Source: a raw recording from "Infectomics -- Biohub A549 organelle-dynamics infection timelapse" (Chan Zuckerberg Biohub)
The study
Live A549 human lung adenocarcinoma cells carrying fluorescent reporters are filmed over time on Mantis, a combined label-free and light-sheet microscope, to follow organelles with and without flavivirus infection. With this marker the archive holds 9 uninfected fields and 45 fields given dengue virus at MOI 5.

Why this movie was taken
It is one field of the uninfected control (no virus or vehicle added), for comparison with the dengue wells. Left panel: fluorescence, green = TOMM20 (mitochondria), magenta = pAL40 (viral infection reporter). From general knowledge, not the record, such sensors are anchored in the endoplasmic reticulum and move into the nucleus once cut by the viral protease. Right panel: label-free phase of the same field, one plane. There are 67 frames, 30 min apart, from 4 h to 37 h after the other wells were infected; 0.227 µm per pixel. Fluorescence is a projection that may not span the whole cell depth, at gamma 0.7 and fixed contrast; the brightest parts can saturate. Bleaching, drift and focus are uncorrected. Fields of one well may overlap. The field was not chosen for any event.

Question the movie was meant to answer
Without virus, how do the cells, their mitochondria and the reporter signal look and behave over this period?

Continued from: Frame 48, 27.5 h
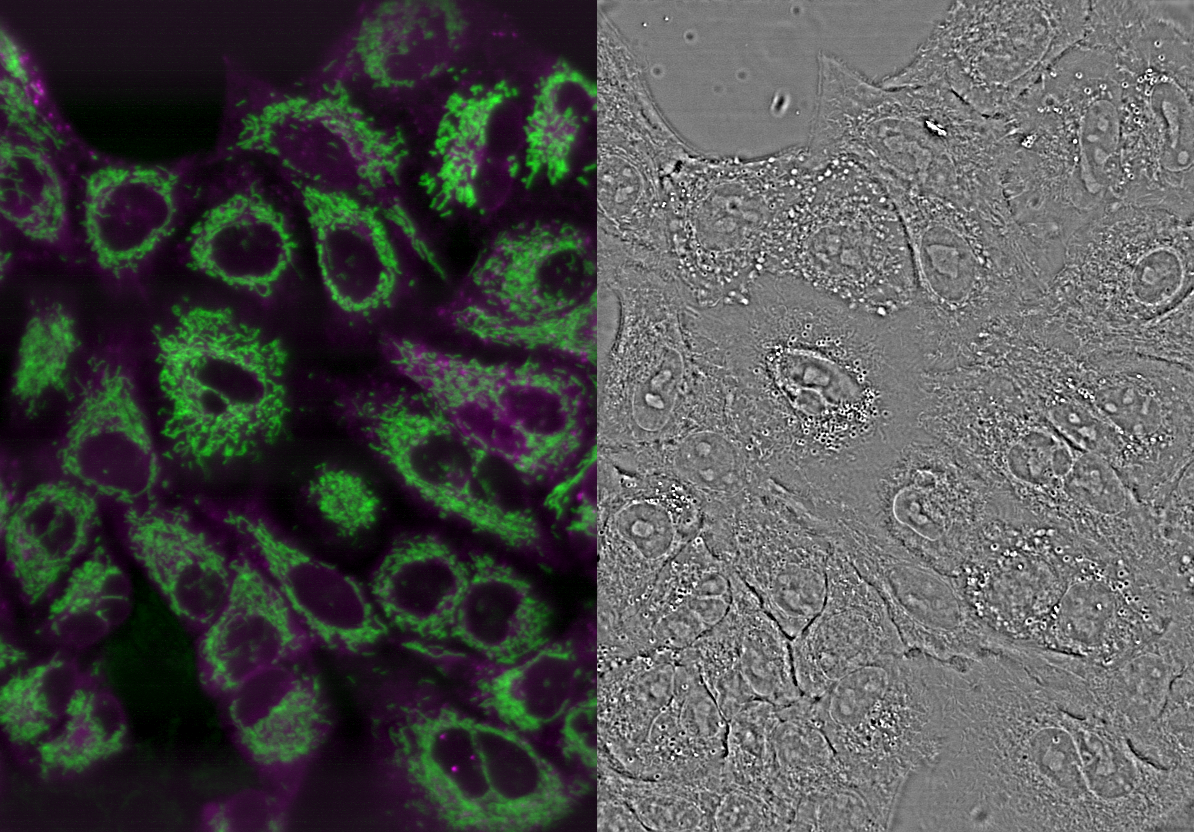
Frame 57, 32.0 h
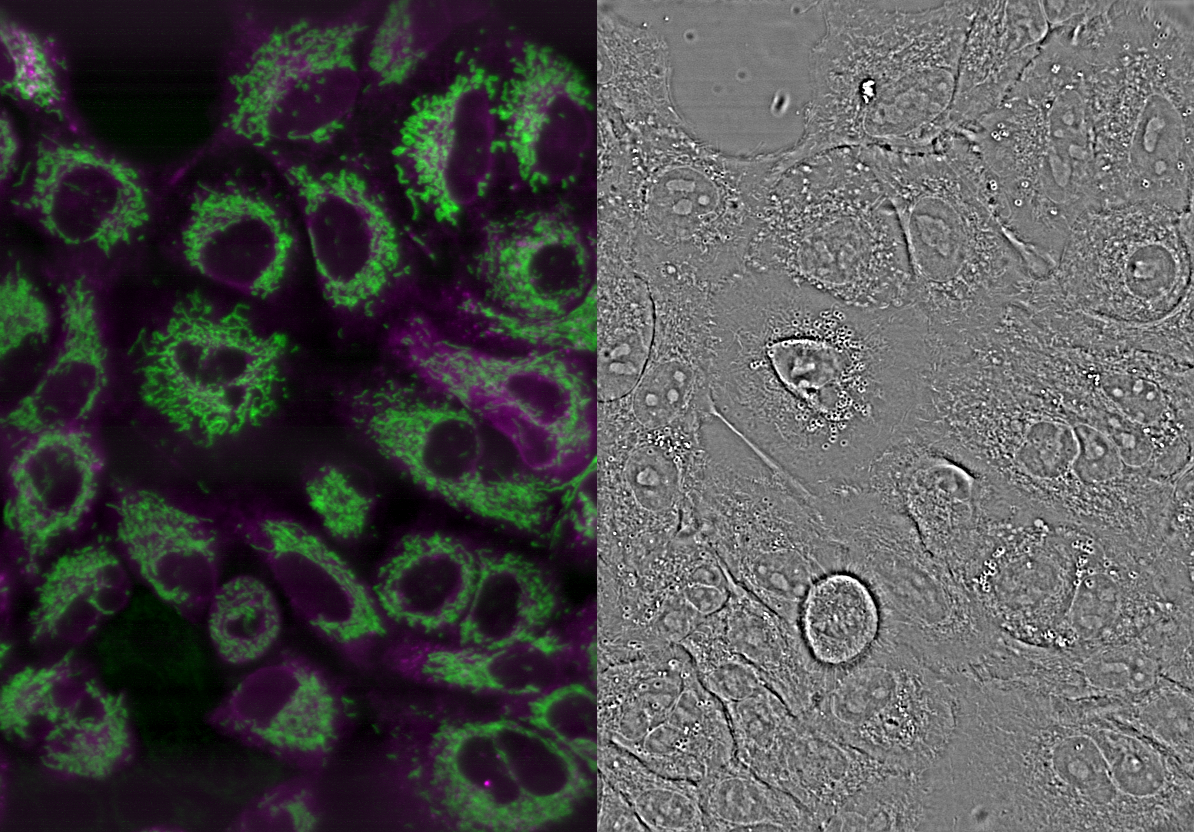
Division continues despite crowding. A cell at the upper edge is flat at 28 h and rounded at 29 h; by 29.5 h it is two round daughters, which flatten by 30 h with their mitochondria around re-formed nuclei. In the lower-left island, a cell still flat at 31 h is a ball at 32 h, its mitochondria scattered around a poorer centre, probably in mitosis; cleavage is not yet seen.

The large droplet-rich cell keeps its radial mitochondrial halo, but its small gap changes position beside the main nucleus and its droplets become one-sided again. Droplets and mitochondria can therefore move independently, perhaps as the nucleus turns or reshapes.

The upper-island daughters lose most refractile vesicles again, and the middle cell's mitochondria thin on one side. pAL40 is now clearly strongest in the right-hand cell that holds two adjacent nuclei. Both nuclei stay at about half the level of its cytoplasm, each outlined by a brighter rim. The signal is therefore cytoplasmic and envelope-associated, as expected for uncut ER-held reporter, not nuclear entry.

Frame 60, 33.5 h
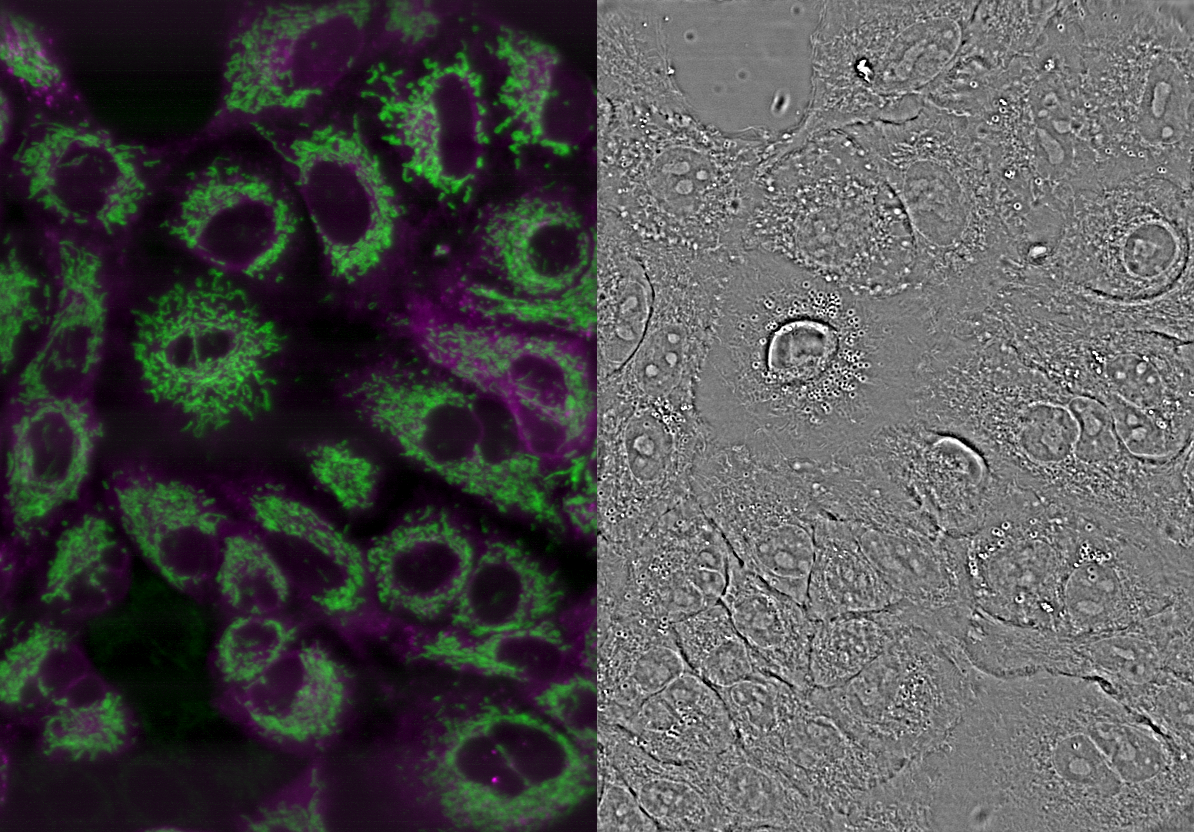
The rounded lower-left cell completed division by 32.5 h, confirming mitosis despite crowding. Its daughters flatten quickly among neighbours, and mitochondria encircle both re-formed nuclei by 33 h. By 33.5 h one daughter has shifted most of its mitochondria into a one-sided cap while its sister keeps a ring, so siblings begin polarising differently within about an hour, perhaps because of their different contacts.

The large droplet-rich cell rounds its pointed nucleus and spreads its droplets more evenly again. The small side gap closes by 32.5 h, while a thin mitochondrial strand still separates two larger gaps, perhaps lying in a nuclear groove. The upper-right daughter re-covers the bare side of its nucleus, again showing reversible polarity.

Where a ridge between right-hand cells withdraws, a small refractile body carrying TOMM20 and pAL40 remains, probably a shed or pinched-off cell fragment. pAL40 shows no clear new nuclear accumulation.

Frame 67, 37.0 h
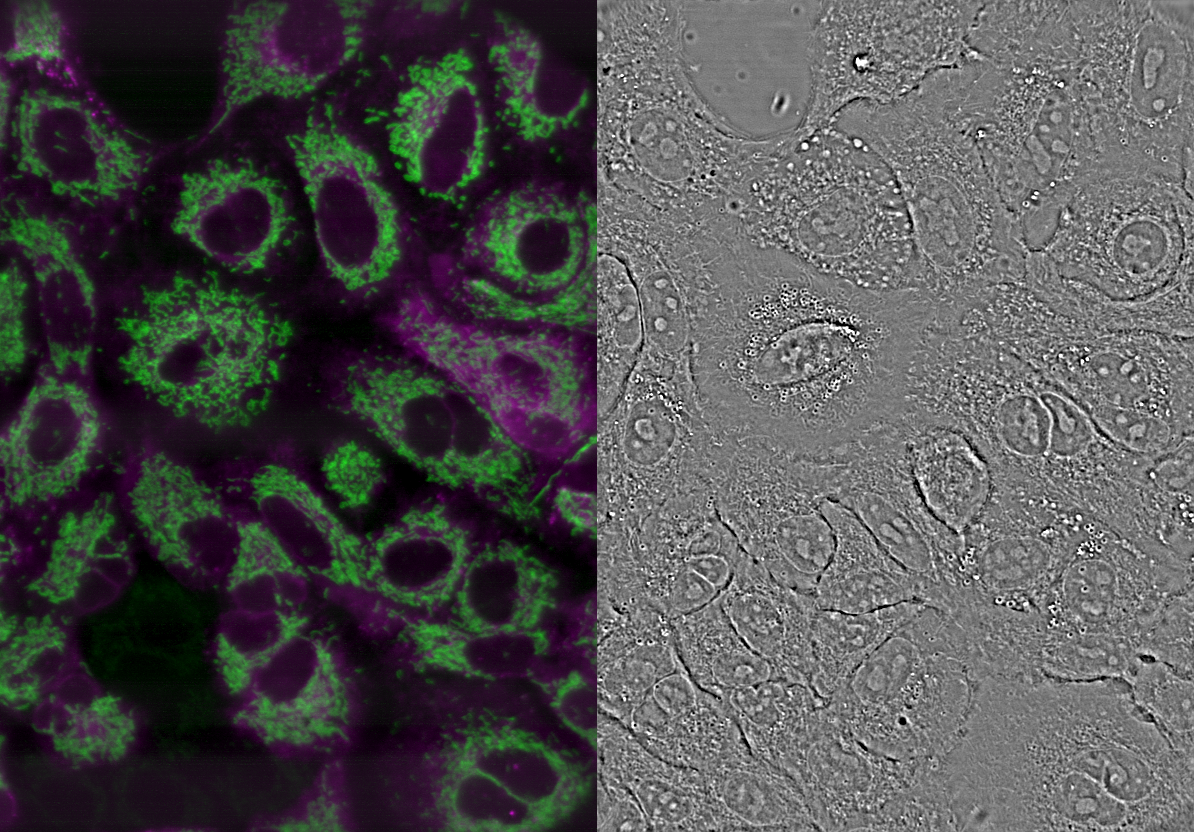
The cells are rearranging their interiors without visible division or death. In the large droplet-rich cell, the nucleus lengthens into a tilted oval by 34 h. The thread-split gaps in its mitochondria become one off-centre, pointed gap by 36 h, smaller than the nucleus. Mitochondria therefore probably overlie much of it, so TOMM20 gaps are a poor guide to nuclear shape here. Its radial halo persists.

The small capped cell below the main island stays compact, its mitochondria bunched, as a raised border replaces its bright upper rim by 36.5 h, perhaps through contraction against neighbours. The newest ring-bearing daughter loses its ring by about 34.5 h, so sibling polarity keeps changing. Refractile vesicles coarsen again in the upper-island daughter. The small fragment soon disappears, so it could have been a transient retraction remnant rather than a lasting shed piece.

pAL40 remains mainly cytoplasmic, brightest in the right-hand cells. By 37 h, this uninfected field shows proliferation, reversible mitochondrial polarity and variable nuclear haze, but no convincing reporter entry.

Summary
A549 cells form an epithelial sheet by spreading, moving and dividing, and they reshape their mitochondria as they do so. At 4 h, islands with open gaps hold dense perinuclear mitochondria. About sixteen divisions follow, from one cleaving by 4.5 h to one by 32.5 h. Twelve are complete by 19 h; later ones at about 22, 26, 29.5 and 32.5 h show that proliferation slows but does not stop as cells crowd. Cells round up, TOMM20 breaks into short, scattered pieces, and cleavage usually comes within about an hour. Daughters then respread and gather mitochondria around re-formed nuclei, lengthening them over the following hours. This fits known mitotic fission followed by fusion and microtubule transport, though neither process was measured.

Edge cells advance with ruffles and lamellae, often with mitochondria ahead of the nucleus, and nearly close the left-hand gap by 27.5 h. Mitochondria shift between one-sided caps, rings and a radial halo, so their polarity is reversible. At 37 h the cells are crowded and look healthy. A possible detachment near 9 h is the only suspected loss.

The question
This movie answers the question for one field. The cells stay attached, divide and fill space (4, 14 and 37 h), and their mitochondria remain extended networks outside mitosis (8.5, 24 and 37 h), without lasting fragmentation or collapse. pAL40 stays cytoplasmic, punctate or at the nuclear rim. Sampled nuclei read about 0.2 to 0.8 of the neighbouring cytoplasm, including newly divided cells and the brightest right-hand cell. In two dengue fields of the same experiment, many nuclei are instead solidly filled and outshine their cytoplasm by 13.5 h, so the haze here should not be mistaken for infection. A published ER-anchored dengue reporter behaves the same way, entering nuclei from about 8 h after infection [PMC9640912].

The control signals are not constant. Bright pAL40 puncta fall from over 400 in the field to about 110, and TOMM20 within cells falls by about 40%; two other uninfected fields of this well fall too. Bleaching is likely, but turnover is not excluded.

Limits remain. Projection mixes nuclear signal with overlying cytoplasm. Some lower-left cells show almost no reporter yet divide (15–16 and 26 h), so they could not report infection. One well cannot give the range for uninfected cells.

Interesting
1. The large droplet-rich cell never visibly divides in 33 h, although neighbours do. It stays very spread and keeps a body about 5 µm wide beside its nucleus that excludes pAL40. A flat cell with two abutting nuclei at the lower right also never divides. They could be polyploid or senescent, the first perhaps with a micronucleus. The lack of division is clear, but the cause is a guess. DNA and lamin labelling, EdU and senescence-associated β-galactosidase would test it.

2. pAL40 puncta pass unequally to daughters (about 5 and 12 h), then dwindle across the field faster than the diffuse signal. I am sure of both. A long-lived lysosomal or aggregate pool that bleaches while ER reporter is resynthesised would fit, but is untested. Lysosome markers and fields imaged less often would help.

3. Refractile vesicles in the upper-island daughters appear at 13 h, fade, return strongly by 24 h, fade by 32 h and coarsen again by 37 h. They could be macropinosomes, lamellar bodies or swollen endosomes. The cycling is probably real, though focus may contribute. Dextran uptake, lipid dyes and LAMP1 labelling in focal stacks would distinguish these.

